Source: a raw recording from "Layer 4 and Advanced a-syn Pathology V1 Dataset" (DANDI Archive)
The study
Alpha-synuclein preformed fibrils, which seed Lewy-like aggregates, were injected into mouse primary visual cortex (V1), and neuronal calcium was imaged there in vivo months later. The file does not say whether this mouse received fibrils or was a control.

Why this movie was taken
It is one of many recordings made to follow V1 activity, here in a live Scnn1a-Cre:GCaMP8s mouse 6 months after injection, during a visual stimulation run labelled DG (read as drifting gratings). Stimulus times are not stored. GCaMP8s, targeted mainly to layer 4 excitatory neurons, brightens when they fire; it does not label aggregates. Left: two-photon fluorescence, fixed contrast. Right: same field, dF/F above each pixel's 30th percentile in this clip, 0% (black) to +77% (white); drops below baseline are not shown, fine speckle is noise and embossed edges are motion. Raw rate 10 Hz, 4 frames averaged, so 0.4 s per frame; 150 frames, 0 to 59.6 s on the clip clock, cut from raw frames 72-671 of 1500. Frames rigidly aligned and smoothed; bleaching not corrected. Scale not recorded; the picture may be rotated or mirrored. The clip was not chosen for its content and may be uneventful.

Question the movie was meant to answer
Which labelled cells, if any, change in fluorescence during the run, when and where, and are any changes shared across the field or confined to single cells?

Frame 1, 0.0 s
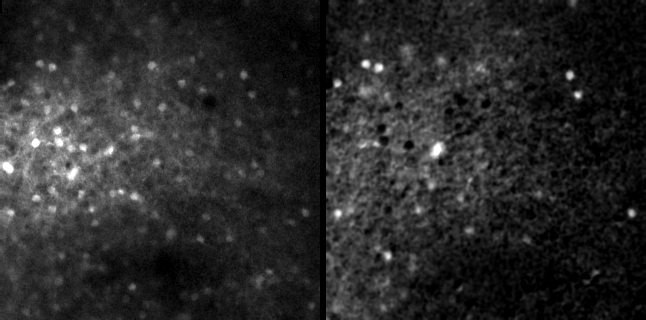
These are excitatory neurons of mouse V1, mostly layer 4 cells, which receive visual input from the thalamus and pass it on to other cortical layers. When one fires, calcium enters through voltage-gated channels and GCaMP8s brightens. The sensor rises quickly, but its slower decay and the 0.4 s averaging blur individual spikes, so a bright soma probably reflects recent firing. The run asks whether cells respond singly or together during what are probably drifting gratings, which in healthy V1 drive cells according to orientation and direction. The wider study asks whether alpha-synuclein pathology alters such activity, but this mouse's treatment is unknown and aggregates are unlabelled.

At the start, activity is sparse. Roughly ten scattered somata stand well above their own baselines, the strongest near the edge of the brightly labelled region, along with two adjacent cells and a few distant ones. Several of the brightest somata in the raw image are dark in dF/F, so they are at or below baseline now; their brightness probably reflects expression, focus or resting calcium. The haze between somata is probably neuropil plus out-of-focus fluorescence, and it shows only a weak, grainy elevation. The unlabelled dark gaps are probably blood vessels. One frame cannot show whether the elevated cells are rising or decaying, or whether a stimulus is on.

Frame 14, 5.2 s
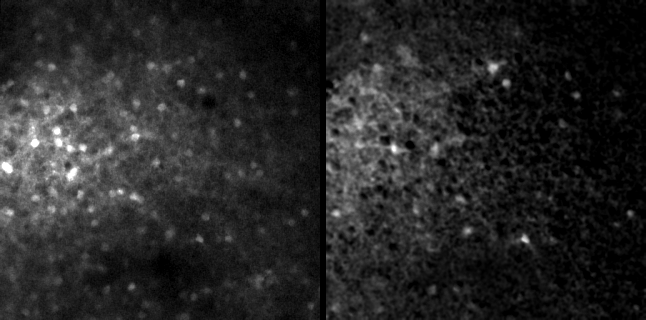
The neurons active at the start fall quiet over about five seconds, and a different few take over. The strongest cell, near the edge of the brightly labelled region, holds its full signal through 3.6 s, drops at 4.0 s and is down by about half at 5.2 s. GCaMP8s signals from brief firing usually decay within about a second, so this cell probably kept firing. Its neighbour rises around 1.6 s, is strongest near 2.8 s and fades sooner, while one of the adjacent pair dims before the other, so cells overlap without moving in lockstep. Another soma lights up by 3.2 s and is fading at 5.2 s, when a cell beside it and a distant one have just brightened. Such turnover could reflect a change of grating or spontaneous firing.

At 5.2 s the neuropil of the densely labelled region is elevated around somata that mostly stay dark, suggesting shared input or dendritic and axonal activity. However, the opposite side darkens simultaneously, and resting somata that were blurred at 4.8 s are sharp again, so a tilt or focus shift may contribute.

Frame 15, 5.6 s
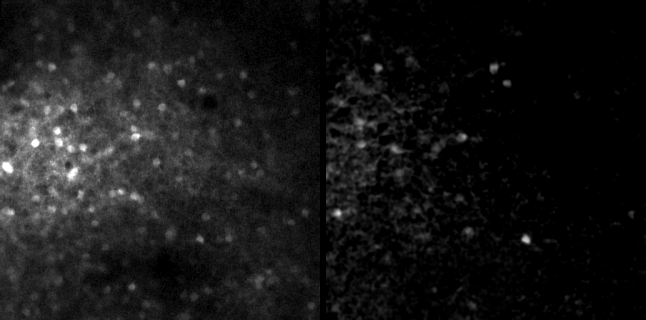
The broad neuropil elevation collapses within 0.4 s, while individual neurons stay bright. The haze in the densely labelled region fades to patches, and the sparsely labelled side falls almost entirely to or below baseline, including areas with few labelled cells. A synchronous drop in synaptic and axonal input could lower neuropil calcium this widely, because out-of-focus neuropil also lights areas without labelled cells. A focus shift or tilt is a weaker explanation for the whole loss: refocusing should sharpen the resting somata as haze clears, and instead their contrast slips slightly along with it. Movement may still contribute, so the cause is not settled.

Against that fall, the distant soma that had just brightened stays strong, and the two neighbouring cells persist, though dimmer. A few somata in and beside the dense region now stand out more, including one at its inner edge that was barely elevated before. Their calcium is probably still high from recent firing, but for the newest one, moving into focus could look the same. Any real spiking here remains confined to scattered cells.

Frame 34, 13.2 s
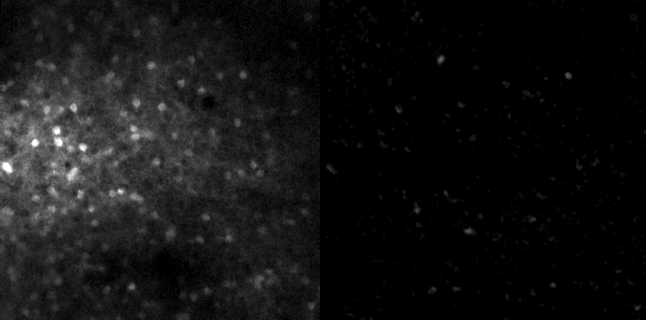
Two small groups of neurons fire in turn. The distant soma and the neighbouring pair sink by 6.8 s. At 8.0 s the distant cell stays dim although the field as a whole has brightened, yet all three stand out again at 9.6 s. Their repeated joint activity suggests shared drive, perhaps similar grating preference, though two occurrences could be coincidence. By 10.8 s they have faded and a different, widely separated set is active, led by a sparsely surrounded soma at its strongest. That cell declines by 12.0 s while another in the set strengthens, so their firing probably overlaps but differs in timing.

The whole field dips at 6.8 s, peaks at 8.4 s, rises again at 12.0 s and dips at 13.2 s, including where labelled cells are few. From 6.8 to 8.4 s the background gains about 30% while the contrast of resting somata gains only about 6%. Changing excitation would scale both alike, and axial movement would blur the somata, which happens clearly only at 8.8 s. A calcium rise shared across the neuropil therefore fits most of these swings better, though small focus shifts may add to them. The last dip probably exaggerates the second group's fading, but its faint remnants suggest its calcium is mostly clearing.

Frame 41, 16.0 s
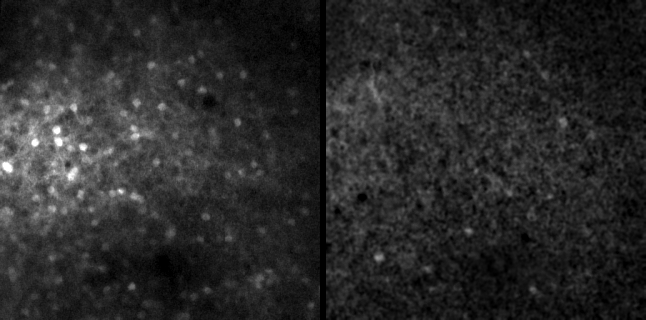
One neuron at the lower margin of the densely labelled region gives the clearest single-cell response here. Its calcium becomes detectable at 14.0 s and is strongest at 15.2 s, while most of the field stays at or below baseline. It barely exceeds the haze at 15.6 s and is lost in it by 16.0 s. That isolated rise and fall fits a short bout of firing.

As it fades, the whole field brightens abruptly, gaining about a quarter between 15.2 and 16.0 s to a similar proportion in dense and sparse areas. Resting somata stay as sharp as before, so synchronized synaptic or axonal input is likelier than a focus change. A few somata stay dark against this haze, including one beside the recently active cell, probably because they are quiet while the neuropil around them rises.

Two widely separated lower-field cells become clear at 15.6 s; one is fading by 16.0 s while the other holds its signal, and a distant soma emerges. Activity therefore still looks sparse and staggered, although movement may affect that newest cell.

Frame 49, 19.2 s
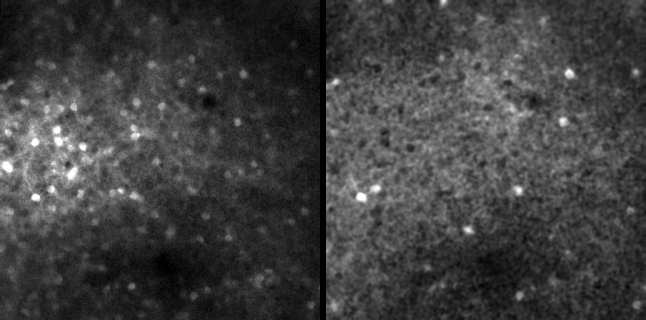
More excitatory neurons become active together here than at any time since the opening seconds, but still one after another. The distant soma that emerged at 16.0 s was truly firing: it strengthens by 16.4 s and stays the clearest cell at 17.2 s, when the rest of the field falls to or below baseline, so focus alone is an unlikely explanation. By 18.0 s several scattered cells join, one of them strong at 18.4 s with a thin process beside it; two fade by 18.8 s, while others persist. Another distant cell then becomes strong, and two neighbours at the lower margin of the dense region brighten through 19.2 s. The stronger of them was dark at 16.0 s, so it was quiet rather than unresponsive.

Neuropil rises alongside from 17.6 to 19.2 s. It builds over about two seconds while the resting somata stay sharp and gain far less than the background, so many look dark within it. This favours shared synaptic or axonal activity, and a small rise in the unlabelled gaps is expected from out-of-focus neuropil. A grating could be driving this, but its timing is unknown.

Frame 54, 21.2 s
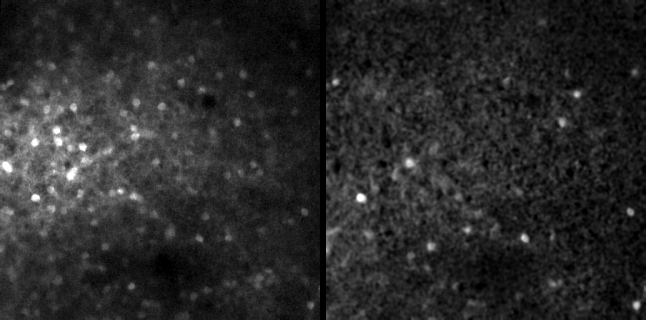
These excitatory neurons lose part of their broad shared elevation but keep firing in a scattered, changing set. The neuropil signal falls mainly between 19.6 and 20.0 s, rebounds at 20.8 s and is still modestly raised at 21.2 s. Synaptic and axonal drive could be waning unevenly; the sparse side moves with the rest, but the resting somata stay equally sharp, so focus explains little of it.

The two neighbours at the lower margin of the dense region now separate. The weaker is lost within 0.4 s, while the stronger dims through 20.4 s, then recovers by 20.8 s and stays bright at 21.2 s. A second bout of firing would explain this, although other somata also dim around 20.4 s, so movement may exaggerate the dip.

Inside the dense region, a soma not distinct at 19.2 s lights up at 19.6 s and remains elevated, probably through continued firing. One distant cell fades as a nearby one brightens at 20.8 s, and a few cells below the dense region stand out at 21.2 s. Somatic activity therefore does not simply follow the neuropil.

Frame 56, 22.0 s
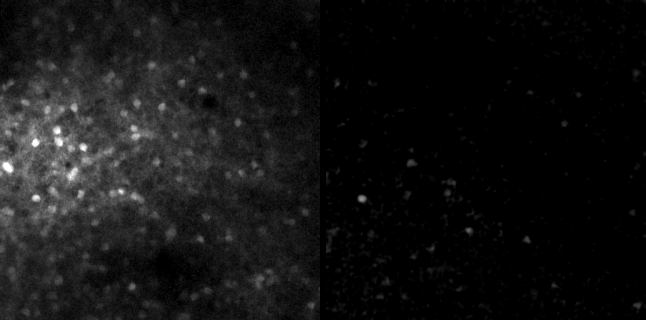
Most of these neurons fall quiet or nearly so within 0.8 s, with no new strong responder replacing them. The two distant neighbours in the sparse region lose most of their signal by 21.6 s, more than the haze around them, so they have probably stopped firing and are clearing calcium. The strong cell at the lower margin of the dense region and the soma inside it both dim but remain distinct at 22.0 s. The first is still the brightest cell, so its calcium probably stays high from its recent second bout.

Neuropil falls from its modest elevation to or below baseline almost everywhere by 22.0 s, sparse areas included. Resting somata lose a little contrast rather than sharpening as the haze goes, so waning shared input is a better explanation than refocusing. Patchy, dark-edged signals beside the dense region at 21.6 s do show slight tissue movement, which may add to the loss. The surviving somata again show activity confined to single cells.

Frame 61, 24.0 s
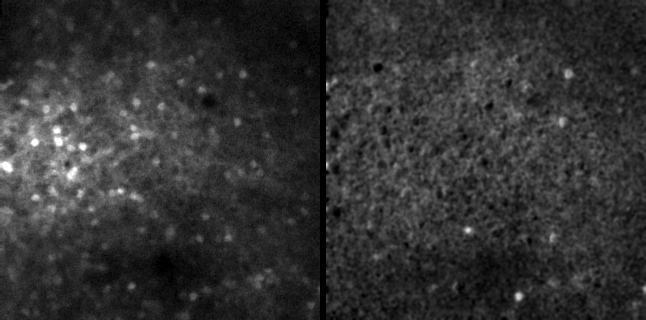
These neurons move from near silence into a new mix of shared and single-cell activity. The strong cell at the lower margin of the dense region fades steadily and merges into the haze by 23.6 s. Because the haze is rising meanwhile, the cell is probably clearing calcium after firing stops.

Other cells take over at different times. A distant soma in the sparse region appears at 22.8 s, peaks at 23.2 s and then weakens, alongside a brief patch beside the vessel. A cell below the dense region, faint at 22.0 s, strengthens through 24.0 s, so it probably keeps firing. Another lower-field cell becomes strong only at 24.0 s.

Neuropil rises from 22.8 s, first on the sparse side, then everywhere. The background gains about a quarter by 24.0 s while the resting somata neither blur nor gain much, which fits spreading synaptic or axonal activity, possibly grating-driven. The unlabelled gap brightens by nearly as large a fraction, probably from out-of-focus neuropil. A slight sideways displacement at 24.0 s may explain some dark somata, but a tilt is not needed for the rise itself.

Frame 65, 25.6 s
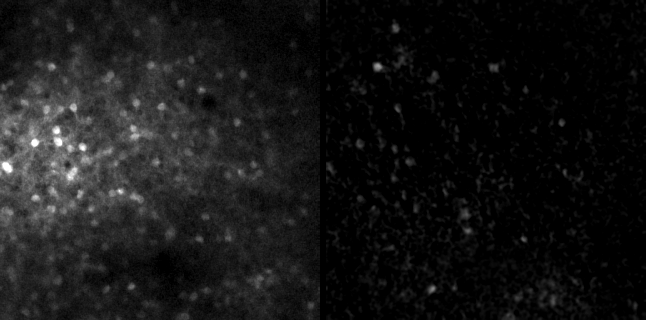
The shared activity in these neurons peaks and then collapses, while a new scattered set briefly fires. Neuropil stays elevated through 24.4 s and is strongest at 24.8 s, especially along the upper margin of the dense region. It drops sharply by 25.2 s and is at or below baseline almost everywhere by 25.6 s. The resting somata do not sharpen as it goes, so waning synaptic and axonal drive explains the loss better than a return to focus, even though sparse areas dim as well.

Against that fall, a soma at the upper margin, dark until 24.4 s, becomes the brightest cell at 25.2 s and dims by 25.6 s. It probably fired, although its earlier darkness may partly reflect small displacement. A lower-field cell follows a similar course, emerging at 24.8 s. Meanwhile, the lower-field cell that was strong at 24.0 s fades, while the one below the dense region weakens but persists.

Several faint somata and a thin process inside the dense region appear only at 25.6 s; a small movement is as plausible as firing.

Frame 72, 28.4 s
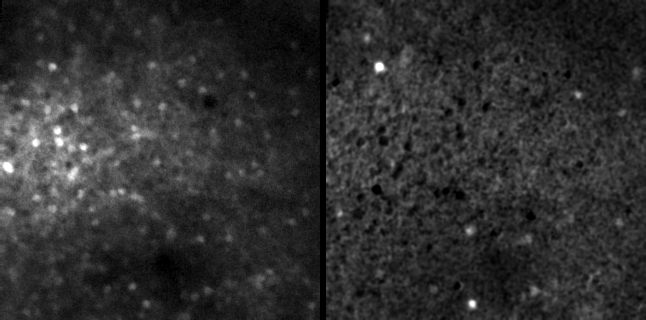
Two widely separated neurons now give the strongest sustained responses of this stretch. The upper-margin soma I took to be fading stays visible while almost everything else is at or below baseline at 26.0-26.4 s, then reaches the display maximum by 27.2 s. A lower-field soma, barely detectable at 26.4 s, climbs equally high. Both remain bright through 28.4 s, so they are probably still firing and may share drive, such as a grating they both prefer. Saturation hides differences in their peak timing.

A distant cell and one beside the vessel gap, both present at 27.2 s, weaken afterwards, while the cell below the dense region persists. A soma inside that region is lost by 27.6 s.

Neuropil is raised by 27.2 s, dips slightly, then jumps at 28.4 s. Input may contribute, but the raw somata soften as many turn dark in dF/F, so defocus probably explains much of that jump and those cells are not necessarily suppressed.

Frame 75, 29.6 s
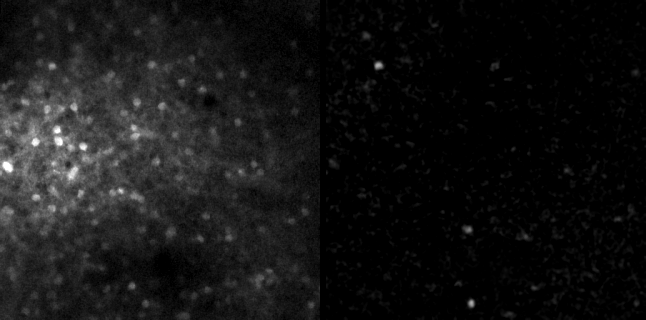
The two strongly active neurons now decline together, probably because their firing is easing and calcium is being cleared. The upper-margin soma and the lower-field soma both dim gradually from 28.4 to 29.6 s, yet remain the clearest cells at the end. Their overlapping rise and fall strengthens the case for shared drive, such as a common grating preference, though it does not establish it. The cell below the dense region also weakens but persists, whereas a distant soma is lost by 28.8 s.

The surrounding neuropil follows a different course: it stays raised through 28.8 s, drops sharply by 29.2 s and is at or below baseline almost everywhere by 29.6 s. Waning input could contribute, but the raw somata sharpen as the haze falls, supporting the earlier defocus reading. That loss of haze probably exaggerates the active cells' decline. The somata that looked dark at 28.4 s show no clear response afterwards, so most neurons here appear quiet.

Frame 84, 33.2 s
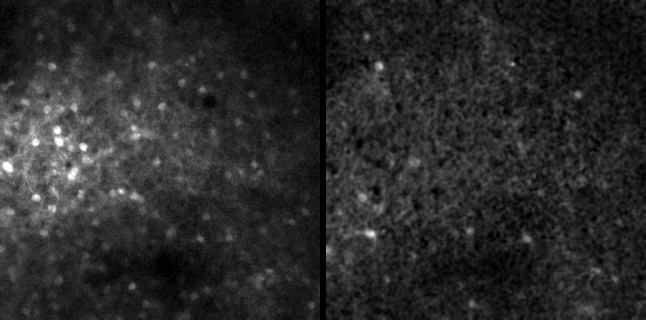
The two cells that had declined together go quiet, and activity passes to other scattered neurons. The upper-margin and lower-field somata keep fading through 30.8 s, consistent with calcium clearance. The cell below the dense region instead recovers by 31.2 s and stays strong through 32.0 s, probably from renewed firing, then weakens. A soma above the dense region is strongest at 31.2-32.0 s, while one at its lower edge brightens more briefly, so their firing overlaps but differs in duration.

At 33.2 s the upper-margin soma brightens again while its former partner stays faint, so any shared drive is not consistent. A cell below the dense region abruptly becomes the brightest, with a thin process beside it, and a sparse-side soma also appears.

Neuropil rises from 30.8 s, first in the dense region, then almost everywhere by 31.2 s. Spreading input is possible, but the second jump at 33.2 s comes with sharply dark somata and a newly visible process, so movement or refocusing may exaggerate those newest responses.

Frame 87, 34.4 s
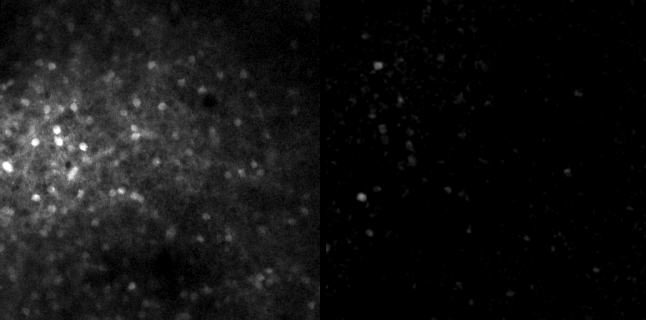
Most of these neurons fall quiet or nearly so, while two keep a sustained calcium signal. The upper-margin soma and one at the lower edge of the dense region both stay bright through 34.4 s. The lower-edge soma is the clearest cell by the end, holding its signal while the haze around it is lost, so both have probably kept firing.

The cell below the dense region, the brightest at 33.2 s, dims stepwise and is faint by 34.4 s. Its soma outlasts the thin process beside it, which is already gone at 33.6 s. Firing followed by calcium clearance therefore looks more likely than refocusing alone, although movement probably exaggerated its peak. The sparse-side soma and a lower-field cell fade similarly.

Neuropil collapses within 0.4 s, recovers slightly on the dense side at 34.0 s, then drops almost everywhere. The loss is fast and broad, but the resting somata do not sharpen as the haze clears, so waning shared input is more likely than a focus change. Several faint somata that emerge inside the dense region at 34.4 s could still reflect a small shift.

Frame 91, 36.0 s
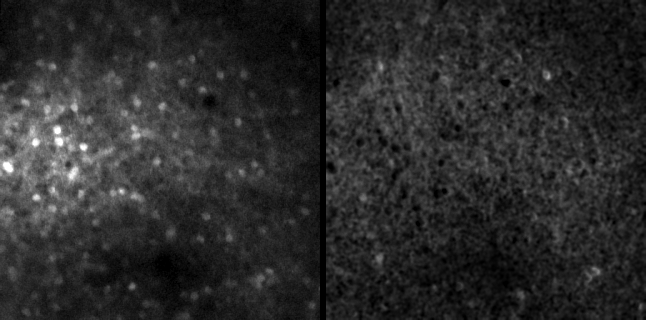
The two neurons with sustained signals wind down, and no strong responder replaces them. The upper-margin soma dims from 34.4 s and is faint by 35.2 s. The one at the lower edge of the dense region holds through 34.8 s, then fades until it barely exceeds the haze at 36.0 s, so both are probably clearing calcium as firing eases. Two sparse-side somata respond modestly at 34.8 s. The mid-field one soon weakens, while the lower one lasts through 35.2 s, suggesting brief, separate bouts of firing.

Neuropil is almost absent at 35.2 s, returns in patches by 35.6 s and jumps across the whole field at 36.0 s. The background gains about a quarter in these 0.8 s, while the resting somata hardly change in contrast or sharpness, so shared synaptic or axonal input is a likely cause. A slight sideways shift at 36.0 s is real but small. It can explain why several faint somata that emerged inside the dense region at 34.4 s now turn dark in the same places; those changes need not be firing or silencing.

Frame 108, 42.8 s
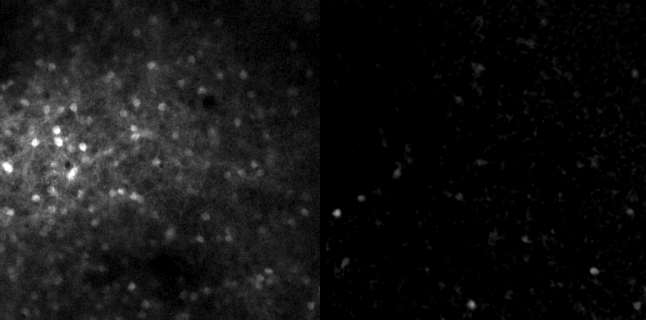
These neurons move from near silence through broad shared rises into a widely spaced set of individual responses. Somatic activity is low through 38.4 s, apart from one sparse-side cell briefly active near 36.4 s and a weak field-wide rise at 37.6 s. Neuropil then brightens strongly by 39.2 s, by about a quarter and to a similar proportion in dense and sparse areas. Raw somata stay sharp, so synchronized synaptic or axonal activity, possibly grating-driven, is plausible, though motion may contribute.

A soma at the lower edge of the dense region, faint since 36.0 s, brightens with that rise and remains strong at 40.4 s as the haze falls, so it probably fired in its own right. A second, smaller neuropil rise follows at 41.2 s, and by 41.6 s six other somata stand out across the lower field. Five of them climb within a single 0.4 s step. Their near-joint onset suggests shared drive to selected cells.

At 42.8 s neuropil is at or below baseline almost everywhere. Three of that set remain clear but dimmer, while the lower-edge soma and most others are faint, consistent with calcium clearance.

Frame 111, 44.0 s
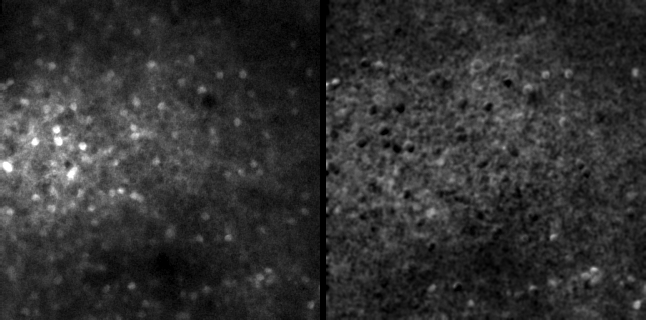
The three neurons still clear at 42.8 s lose signal as their calcium clears, and the tissue then moves from near silence into a broad brightening. The soma beside the dense region's lower margin is faint by 43.6 s and lost in the haze by 44.0 s. A lower-field soma also fades, but the third cell, on the sparse side, dims only until 43.6 s. It then brightens at 44.0 s within a small cluster of neighbours, perhaps through renewed, shared firing.

Neuropil rises first on the upper sparse side at 43.2 s, spreads by 43.6 s, then jumps everywhere at 44.0 s, including over the unlabelled gap. The staggered onset could reflect spreading synaptic or axonal input, and the resting somata keep their contrast through the jump, so defocus is not its main cause. Many cells do show dark, one-sided outlines at 44.0 s, the mark of a slight sideways displacement. Those dark cells need not be suppressed, and the sparse-side somata that emerge only then, including two upper neighbours, are uncertain responders.

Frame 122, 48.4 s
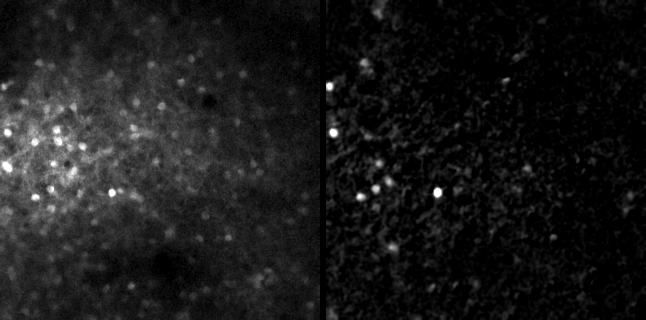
A local group of these neurons is now recruited over several seconds, the clearest clustered activity so far. One member is already visible at 44.4 s, two more somata in the lower dense region light up by 44.8 s, and a fourth joins by 45.2 s; all four are strong at 46.4 s. By 47.6 s one has faded while another nearby cell has joined. This staggered overlap suggests shared drive, perhaps a common grating preference, with each cell firing on its own schedule.

A soma at the region's lower edge, at most faint at 46.8 s, is near the display maximum by 47.2 s with a thin process, probably a neurite, beside it. The process is gone by 48.0 s while the soma stays bright; faster calcium clearance in thin processes could explain this, although focus may contribute. Two cells at the dense region's outer edge also become strong, the upper one by 46.4 s and the lower by 47.6 s. A lower sparse-side soma is bright from 44.4 to 46.4 s and fades, while a distant one fires briefly at 45.6 s.

Neuropil stays raised through 46.8 s, when a real loss of focus blurs the somata, and is near or below baseline by 48.4 s. The surviving somata confirm cell-specific activity.

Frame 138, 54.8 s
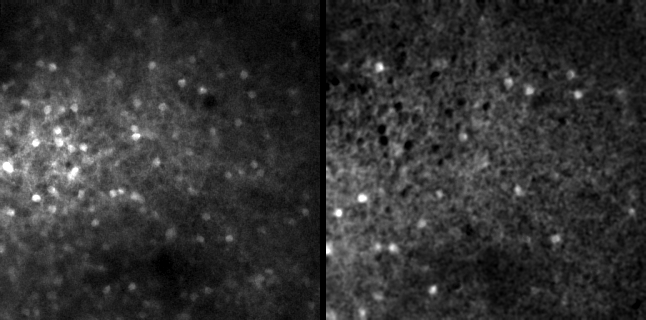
These neurons move from prolonged firing in a few cells to a new, widely spaced set recruited as shared activity builds. The lower-edge soma stays near the display maximum through 51.6 s, then dims until it is faint at 54.8 s. GCaMP8s usually decays faster, so firing probably tapered rather than stopped at once. The two outer-edge cells last through 51.6 s but are lost by 52.8 s; the lower one and the lower-edge soma rise and fall almost together, suggesting shared drive. The local group is already weak by 49.6 s, with remnants through 51.6 s; one member brightens strongly again at 54.4-54.8 s, suggesting a second bout.

Neuropil is almost absent at 49.6 s, jumps across the whole field at 52.0 s, ebbs by 53.2 s, lingering longest on the dense side, and rises again from 53.6 to 54.8 s. A soma below the dense region strengthens from 52.8 s, a lower-field cell follows at 53.6 s, a soma inside the dense region flashes at 54.0 s, and several upper sparse-side cells stand out by 54.8 s. Resting somata stay sharp through both rises, so these look like two separate pulses of synaptic or axonal input, possibly grating-driven, rather than one slow build-up or focus change.

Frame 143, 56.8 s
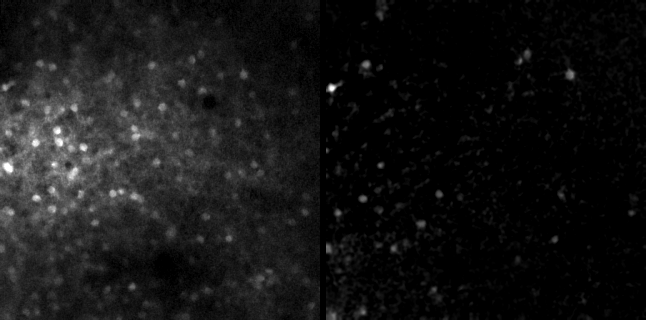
The shared elevation collapses, while firing passes between neighbouring neurons. In the lower dense region, the reactivated member of the local group dims by 55.2 s as the soma beside it reaches the display maximum. That second cell fades from 56.0 s and is nearly lost by 56.8 s, while the first remains modestly elevated. Two neighbours in the upper dense region show a similar exchange, and on the upper sparse side two cells outlast the earlier ones before another strengthens at 56.0 s and stays clear. Nearby cells may share drive but fire on separate schedules, perhaps through different tuning. A distant soma at the sparse edge fires more briefly, strongest at 55.2-55.6 s.

Neuropil stays raised through 56.0 s, then falls almost everywhere within 0.8 s. Resting somata lose contrast slightly rather than sharpening as the haze goes, so waning input is likelier than refocusing. Against this fall, a cell at the dense-side field edge becomes the brightest by 56.8 s. It sits where the upper of the two outer-edge cells was active until about 52 s, so this is probably that neuron's second bout rather than a new cell moving into view.

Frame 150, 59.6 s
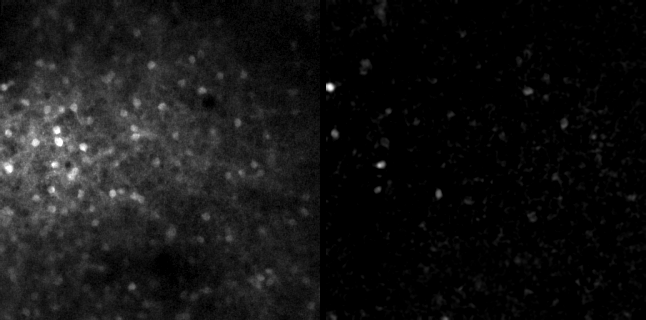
A few neurons fire for seconds at a time while most others and the neuropil stay near or below baseline. The cell at the dense-side field edge dims slightly at 57.2 s, then reaches the display maximum by 58.0 s and holds it to the end. Its persistence while raw somata stay sharp makes sustained firing very likely.

In the lower dense region, one soma emerges at 57.2 s, is strongest around 57.6-58.4 s and fades by 59.6 s, as its neighbour above, weak until 58.8 s, strengthens. A second soma at the field edge builds from 57.6 s, and one at the lower margin persists throughout. These are the same cells that were active together around 47-52 s: both outer-edge cells, the lower-edge soma and two of the local group. Their joint return after several seconds of weak signal suggests an ensemble with shared input or connections, although their individual timing again differs. The upper sparse-side cell fades by 57.6 s, probably clearing calcium, and a lower sparse-side cell responds briefly around 58.8 s.

With little shared signal, these courses point to cell-specific firing. Across the clip, responses are sparse and sometimes clustered, while field-wide swings mostly occur without the somata blurring and so probably carry shared neuropil activity. Without stimulus times, grating tuning remains unproven.

